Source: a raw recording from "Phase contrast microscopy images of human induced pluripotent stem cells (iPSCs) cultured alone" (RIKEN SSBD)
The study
Human induced pluripotent stem cells (iPSCs, clone 253G1) on Transwell inserts were co-cultured above iPSC-derived retinal pigment epithelium (RPE), with anti-PEDF antibody or control IgG, and photographed every few days.

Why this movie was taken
It is the control IgG series, the comparison for the anti-PEDF antibody; only this series is available here. iPSCs are on a Matrigel-coated insert with 8 µm pores; the RPE is on the dish bottom, outside the imaged plane. Medium is ReproFF2 with bFGF and 5 µg/mL control IgG; when IgG was added is unknown. Phase contrast in grey, no fluorescent marker. Three separate photographs of one area, labelled day 4, 6 and 8, were taken at 0, 73.3 and 121.8 h by camera timestamps. Scale 1.25 µm per pixel, about 1500 by 380 µm. Frames were aligned by rotation and shift, cropped, evened for lighting and given one fixed contrast. Brightness and focus are not comparable between days, and single cells cannot be followed. Small round dots at fixed positions are probably membrane pores and a stationary curved fibre probably debris (both inferred). A day 2 photograph is left out because it barely overlaps.

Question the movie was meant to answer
How do the number, arrangement and appearance of iPSCs in this area compare across the three days of co-culture with RPE and control IgG?

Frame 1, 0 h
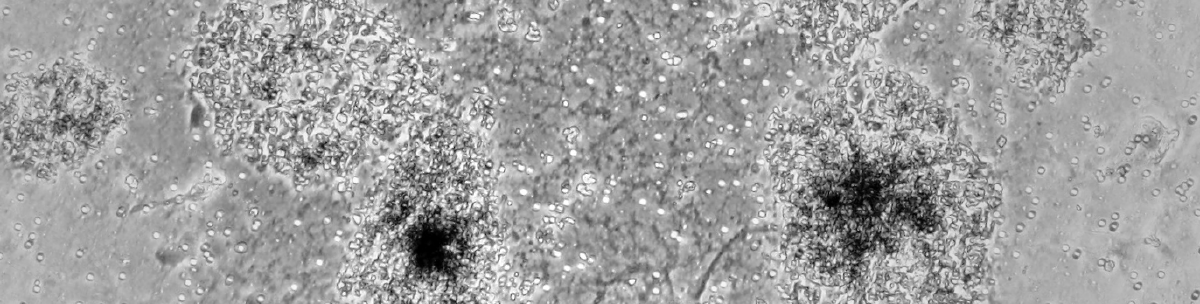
Human iPSCs survive and divide as packed epithelial colonies, held together by E-cadherin and attached through integrins to matrix, here Matrigel, while bFGF supports pluripotency. The RPE below, out of view, shares their medium through the membrane pores. Polarized RPE secretes PEDF, mostly from its apical side (PMC2837203; in iPSC-derived RPE, PMC9325713). What PEDF does to pluripotent cells is disputed: a review contrasts support of embryonic stem cell self-renewal with PEDF-dependent iPSC apoptosis, citing this same study for the latter (PMC4883593). Control IgG should leave PEDF active, so this series asks how the colonies fare with that signal intact; without the anti-PEDF series, it cannot show that PEDF is the cause.

At day 4 the iPSCs are abundant but unevenly arranged. Several colonies, roughly 150 to 300 µm across where visible and mostly cut by the image edge, some of them merging, consist of crowded, rounded, refractile cells. Two have very dark centres, about 115 and 190 µm wide, where cells probably pile into layers thick enough to block light; trapped dead cells could add to this. Their margins are ragged, with loose rounded cells and small clusters nearby, unlike the well-defined edge of a typical compact pluripotent colony, which suggests weakened adhesion or early death, although phase contrast cannot confirm either. Between the colonies lies a flatter, granular surface, which could be thinly spread cells or just the texture of the matrix and membrane; the outer flanks look sparsely occupied. Whether these colonies are growing or already declining cannot be told from one time point.

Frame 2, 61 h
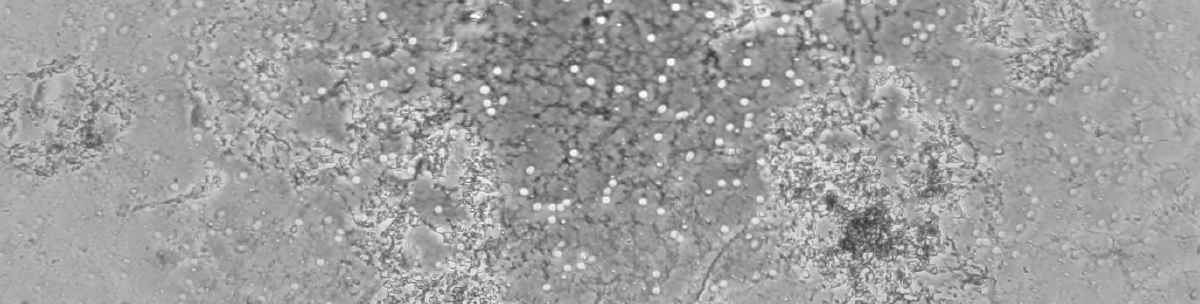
By day 6 (73.3 h by the camera clock), the iPSC colonies have lost more cells than they replaced. The broad colony on the left has broken into patches with cell-free gaps. Its merged neighbour has lost its dark centre, leaving bare openings through which a membrane pore shows. The large right-hand colony still has many loosely packed cells, but its pile has shrunk from about 190 to 65 µm wide and looks paler, and holes have opened around it. Most of the colony above it at the image edge is gone, as are most of the small rounded clusters that lay between colonies. The remnants occupy the same sites without spreading outward, so net loss fits better than growth. Focus may soften contrast, but it would not open these gaps.

Cells probably died and detached, the piled ones perhaps most easily because few touched Matrigel. In human iPSCs, E-cadherin and laminin-integrin signalling together protect against apoptosis (PMC9700348), so if contacts fail, the loss could spread. This agrees with active RPE-derived PEDF, but nutrient depletion, wash-off at medium changes or migration through the pores could contribute. Between the colonies, the dark, net-like pattern is the day 4 texture in the same places, seen with different focus and lighting. Over three days, living iPSCs would be expected to rearrange, so this is probably matrix or membrane texture, or a very immobile layer, rather than cells retracting or elongating.

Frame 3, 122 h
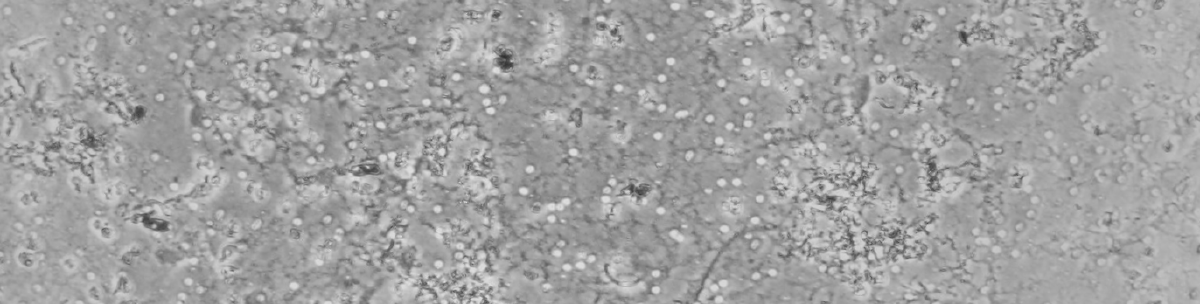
By day 8 (121.8 h by the camera clock), the iPSC colonies show no recovery, and the loss continues unevenly. The large right-hand colony changes most: it has lost its remaining dark pile and persists as a thin, lacy patch. The merged colony on the left has thinned along its rim, while the far-left and broad left colonies, already patchy at day 6, lose comparatively little more, and some of their strands keep their places. Continued death and detachment, with too little division to compensate, probably explains this; whether the stationary strands are living cells or dead residue cannot be told.

Small dark clumps, roughly 15 to 40 µm long, now sit where none were seen before: some in the open area between colonies, others at colony edges or within the old left-hand footprint. Isolated cells or fragments with bright haloes also appear, most strikingly on the left flank, which was nearly empty at day 6, and less on the right. They are probably detached, dying cells and aggregates that resettled, although migrating survivors or small new clusters are possible. The net-like texture between colonies is still in place but fainter, which a focus or contrast change could explain, so it is not evidence of cell loss.

Across the series, crowded, piled colonies become sparse remnants. That fits active PEDF, but this control alone cannot establish PEDF or apoptosis as the cause.

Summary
Human iPSCs survive as adherent colonies that depend on E-cadherin contacts, integrin attachment to Matrigel and bFGF signalling. Here they share medium through membrane pores with RPE, a cell type that secretes PEDF mostly apically (PMC2837203). PEDF has been reported both to support embryonic stem cells and, by this study itself, to kill iPSCs (PMC4883593). Control IgG should leave PEDF active.

At day 4 (0 h), the iPSCs form several crowded colonies with ragged margins; two have dense centres, probably piled cells. By day 6 (73.3 h by camera clock), the colonies have thinned and opened. The merged left colony has lost its dense centre, and the right one keeps a smaller pile. By day 8 (121.8 h), that pile has gone, leaving lacy patches, scattered fragments and small dense clumps between and beside the old colony sites. Loss has outpaced replacement, probably through death and detachment. PEDF could drive this, but nutrient depletion, wash-off, migration through pores or an effect of IgG itself could contribute. The net-like texture between colonies stays in place throughout and is probably matrix or membrane rather than changing cells.

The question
The iPSCs appear to decline in number across the three days, although they were not counted. Their arrangement changes from dense, partly merged colonies (day 4), through perforated colonies with one remaining pile (day 6), to thin patches, fragments and small clumps (day 8). Much of the visible change falls in the longer first interval, but the right colony loses its pile in the second. Their appearance changes from crowded, refractile cells to sparse, irregular remnants. The movie answers partly: the series shows colony breakdown clearly, but piling, focus differences and the inability to follow single cells prevent reliable counts. One area may not represent the insert. Without the anti-PEDF series or death markers, neither PEDF dependence nor apoptosis can be tested.

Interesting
1. Colony interiors can empty while cells remain around them. At day 6, the far-left and merged left colonies have bare openings inside their former outlines. Crowded centres may be starved or poorly anchored. The openings are clear, the cause uncertain; time-lapse with caspase and hypoxia reporters, at several seeding densities, would test it.

2. Colony remnants stay within their old footprints; the small upper-right colony keeps its tapering outer edge through day 8, though its interior thins, and the far-left colony changes little after day 6. These cells may adhere better, may have differentiated or resist PEDF, or may be dead residue still attached. Persistence is fairly secure, the explanation speculative; live/dead, OCT4, lineage-marker, integrin and PEDF-receptor staining would help.

3. Small dense clumps and haloed single cells or fragments appear at day 8, many of them outside the old colonies. They could be resettled dying aggregates or survivors founding new clusters. Their presence is clear, their viability unknown; live/dead and OCT4 staining, replating and continuous imaging would distinguish these. If viable, they would matter for eliminating residual iPSCs from RPE grafts.

